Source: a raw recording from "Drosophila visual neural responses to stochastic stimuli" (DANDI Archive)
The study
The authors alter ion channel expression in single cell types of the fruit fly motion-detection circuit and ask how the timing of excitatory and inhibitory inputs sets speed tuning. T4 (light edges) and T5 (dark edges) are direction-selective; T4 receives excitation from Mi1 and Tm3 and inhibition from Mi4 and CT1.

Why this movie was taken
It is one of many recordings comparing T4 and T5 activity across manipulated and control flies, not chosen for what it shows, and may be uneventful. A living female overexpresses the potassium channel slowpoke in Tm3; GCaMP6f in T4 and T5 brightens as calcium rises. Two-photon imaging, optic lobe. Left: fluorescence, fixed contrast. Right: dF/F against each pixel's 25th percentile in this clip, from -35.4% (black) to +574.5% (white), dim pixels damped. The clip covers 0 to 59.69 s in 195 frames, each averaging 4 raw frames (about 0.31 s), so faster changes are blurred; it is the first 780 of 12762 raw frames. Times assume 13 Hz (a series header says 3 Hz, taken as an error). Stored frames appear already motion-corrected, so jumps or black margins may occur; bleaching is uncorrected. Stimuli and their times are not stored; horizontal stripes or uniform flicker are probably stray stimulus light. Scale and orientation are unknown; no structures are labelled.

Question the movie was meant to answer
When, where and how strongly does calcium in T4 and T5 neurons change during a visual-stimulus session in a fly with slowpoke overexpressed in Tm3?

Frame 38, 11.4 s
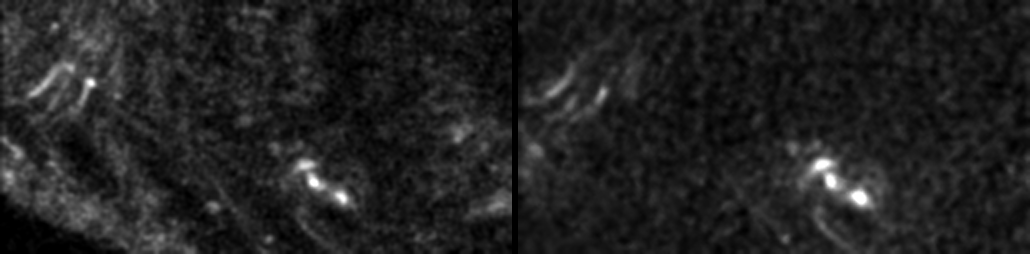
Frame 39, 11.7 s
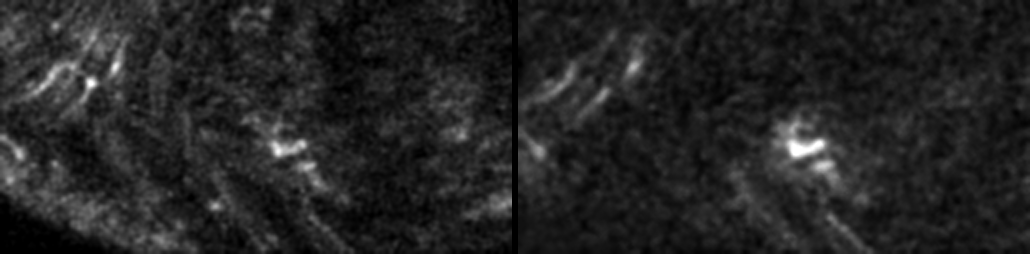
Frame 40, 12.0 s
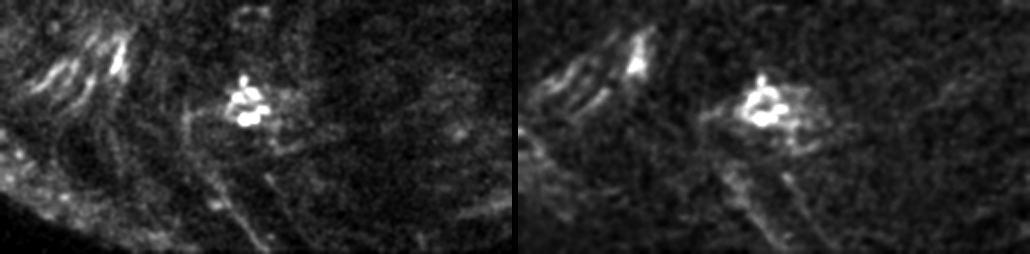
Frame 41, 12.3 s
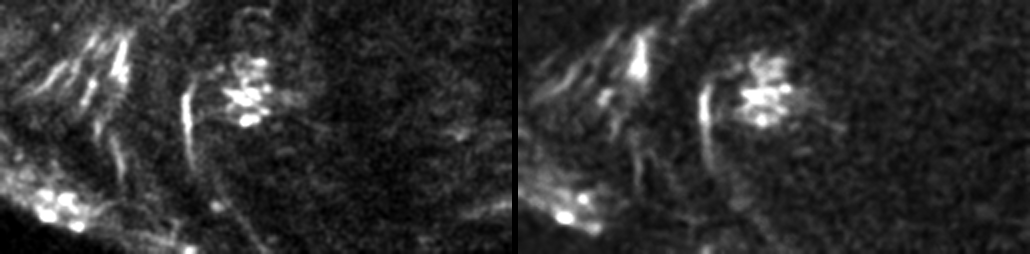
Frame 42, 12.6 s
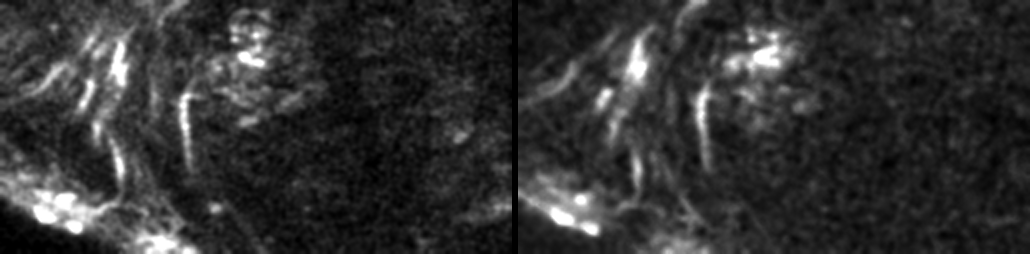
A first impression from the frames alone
Neighbouring rows of T4/T5 swellings carry sweeps in opposite directions, and each row answers both rising and falling light. Seen: bouts one and two (about 10-13.5 s and 23.4-25.2 s) move from the inner field out to the border along one row. Bouts three and four (about 32.9-35 s and 45.5-47 s) start at that border and move inward, mostly along swellings beside the first row. Bout five reuses the first swellings in the order of 11.4-11.7 s. The background, probably stray stimulus light, rises in bouts one, three and five and falls in two and four. Known: T4 and T5 with the same preferred direction share a lobula plate layer, and adjacent layers hold opposite directions. Inference: these are two neighbouring layers, each with T4 and T5 terminals of one preferred direction. The return to the first row in bout five argues against a simple drift of the plane from one row to the other.

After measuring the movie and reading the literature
Neighbouring motion-cell rows fire for opposite sweep directions
In one living fly, two side-by-side rows of motion-cell endings lit up one after another in opposite orders, each row mainly for one sweep direction and for both brightening and darkening, as the known layered map of motion direction predicts.

No stimulus log, layer marker or depth stack exists for this clip, so the names of layers, directions and light signs are inferred. What follows concerns what the pixels show.

T4 and T5 neurons report moving light and dark edges. Their endings are known to lie in four stacked layers of the lobula plate, one per direction, with T4 and T5 of the same direction sharing a layer (PMC5582866). The first reader saw two such layers here, and the measurements agree.

In bouts 1 and 2 the active swellings move from the lower field to the upper border; in bouts 3 and 4 they move back; bout 5 begins as bout 1 did, then the clip ends. Row A carries bouts 1, 2 and 5, and row B, about 30 px to the side, carries bouts 3 and 4. Of 17 swellings found automatically, all 17 answered both a rising and a falling background, and all 17 preferred the same direction in both, 13 of them strongly. The split is not complete: the top of each row also answers one bout of the other direction, at 59% of its own response in both cases.

Drift of the image is below 1 px, and lower row A returned in bout 5. Stray light is diffuse and lasts many seconds, whereas each swelling is active for about one. Averaging four raw frames blurs timing by 0.3 s but cannot reverse an order spread over six or more frames. It is a single optical plane, and the excerpt holds one full sweep of each kind, so repeatability is tested only by the cut-off bout 5.

The fibres differ between light and dark bouts but are partly shared between directions, while the swellings show the opposite pattern. Separate T4 and T5 axons converging on shared layers would do this.

Other flies support the pattern only in part. Reversed travel appears in all three movies that could be tested, though in one control only after sorting pixels, and the dark-edge reversal failed in unsorted swellings of another. Shared direction for both light signs was significant in one of the three (16 of 19), but not in the others (6 of 8, 12 of 20). Both controls show reversed travel, so slowpoke in Tm3 is not needed; the other Tm3-slo movies were spoiled by motion.

The interpretation is supported for this movie and is established knowledge. The source paper could not be read. A related paper sorts T4 from T5 by light and dark edges, so this is probably that routine probe. The finding is real and ordinary.

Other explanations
1. Drift of the plane between rows. Against: shift at most 0.8 px; bout 5 returns to lower row A (Jaccard 0.52 with bout 1). For: slow loss of baseline correlation, and bout 5 is cut off, so only lower row A is re-tested. Likelihood 0.03.
2. Stimuli that differ in position only. Against: the same y range is crossed in opposite order (rho -0.82, n=9 swellings; -0.71 to -0.81 in overlap pixels). Likelihood 0.02.
3. Stray light or display scaling. Against: background is diffuse and stays high about 10-12 s, swellings 2-4 frames; background was subtracted. Likelihood <0.01.
4. Rows are T4 versus T5. Against: 17 of 17 swellings answer both light signs. Likelihood 0.02.
5. An effect of slowpoke in Tm3. Against: reversed travel also occurs in both controls. The other Tm3-slo flies were not testable, so quantitative differences are untested. Likelihood 0.01.
6. Two parts of one layer at different depths, with directions split by depth. Not excluded without a z-stack; unlikely given the known one-direction layers. Likelihood 0.02.

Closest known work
Nearest: PMC5582866 (opened). It states that T4 and T5 of one preferred direction share a lobula plate layer (1 front-to-back, 2 back-to-front, 3 up, 4 down) and measures layer direction selectivity of about 0.8, with ON and OFF edges too. Same: direction layers serving both light signs. Differs: no Tm3-slo fly; here single sweeps are followed along the rows. Nothing conceptual is left as new; only the example in this genotype. 
PMC5047565 (opened): separate regions of T4/T5 terminals respond to four grating directions. Differs: gratings; light and dark not separated. 
PMC12488493 (opened): T4 types project to layers 1-4; bright and dark edges isolate T4 and T5. Differs: mainly anatomy and electrophysiology. 
PMC10522332 (opened): sorts T4/T5 regions by light/dark edges. Differs: no row map. 
Maisak et al. 2013 is cited there as the original map; I did not find or open it.

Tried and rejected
Whole-frame peak-time comparison gave no reversal for rec_15982547 (rho about 0); it appeared only after sorting pixels by direction, which is weaker evidence. Unsorted swellings in that movie were too few for a time-order test. Pixel agreement between light signs (92.5% main; 88%, 71%, 78% in rec_15982547, rec_15983284, rec_15982571) overstates independence because neighbouring pixels are correlated; I replaced it with counts of swellings and shuffles. In those three movies many swellings answered only rising light (11 of 21, 24 of 45, 14 of 37), so both-sign responses are not general. Motion-damaged movies were dropped: rec_15982290 gave inconsistent correlations, rec_15982454 has repeated black-out steps. Per-pixel light/dark index was not decisive. A check failed (missing module).

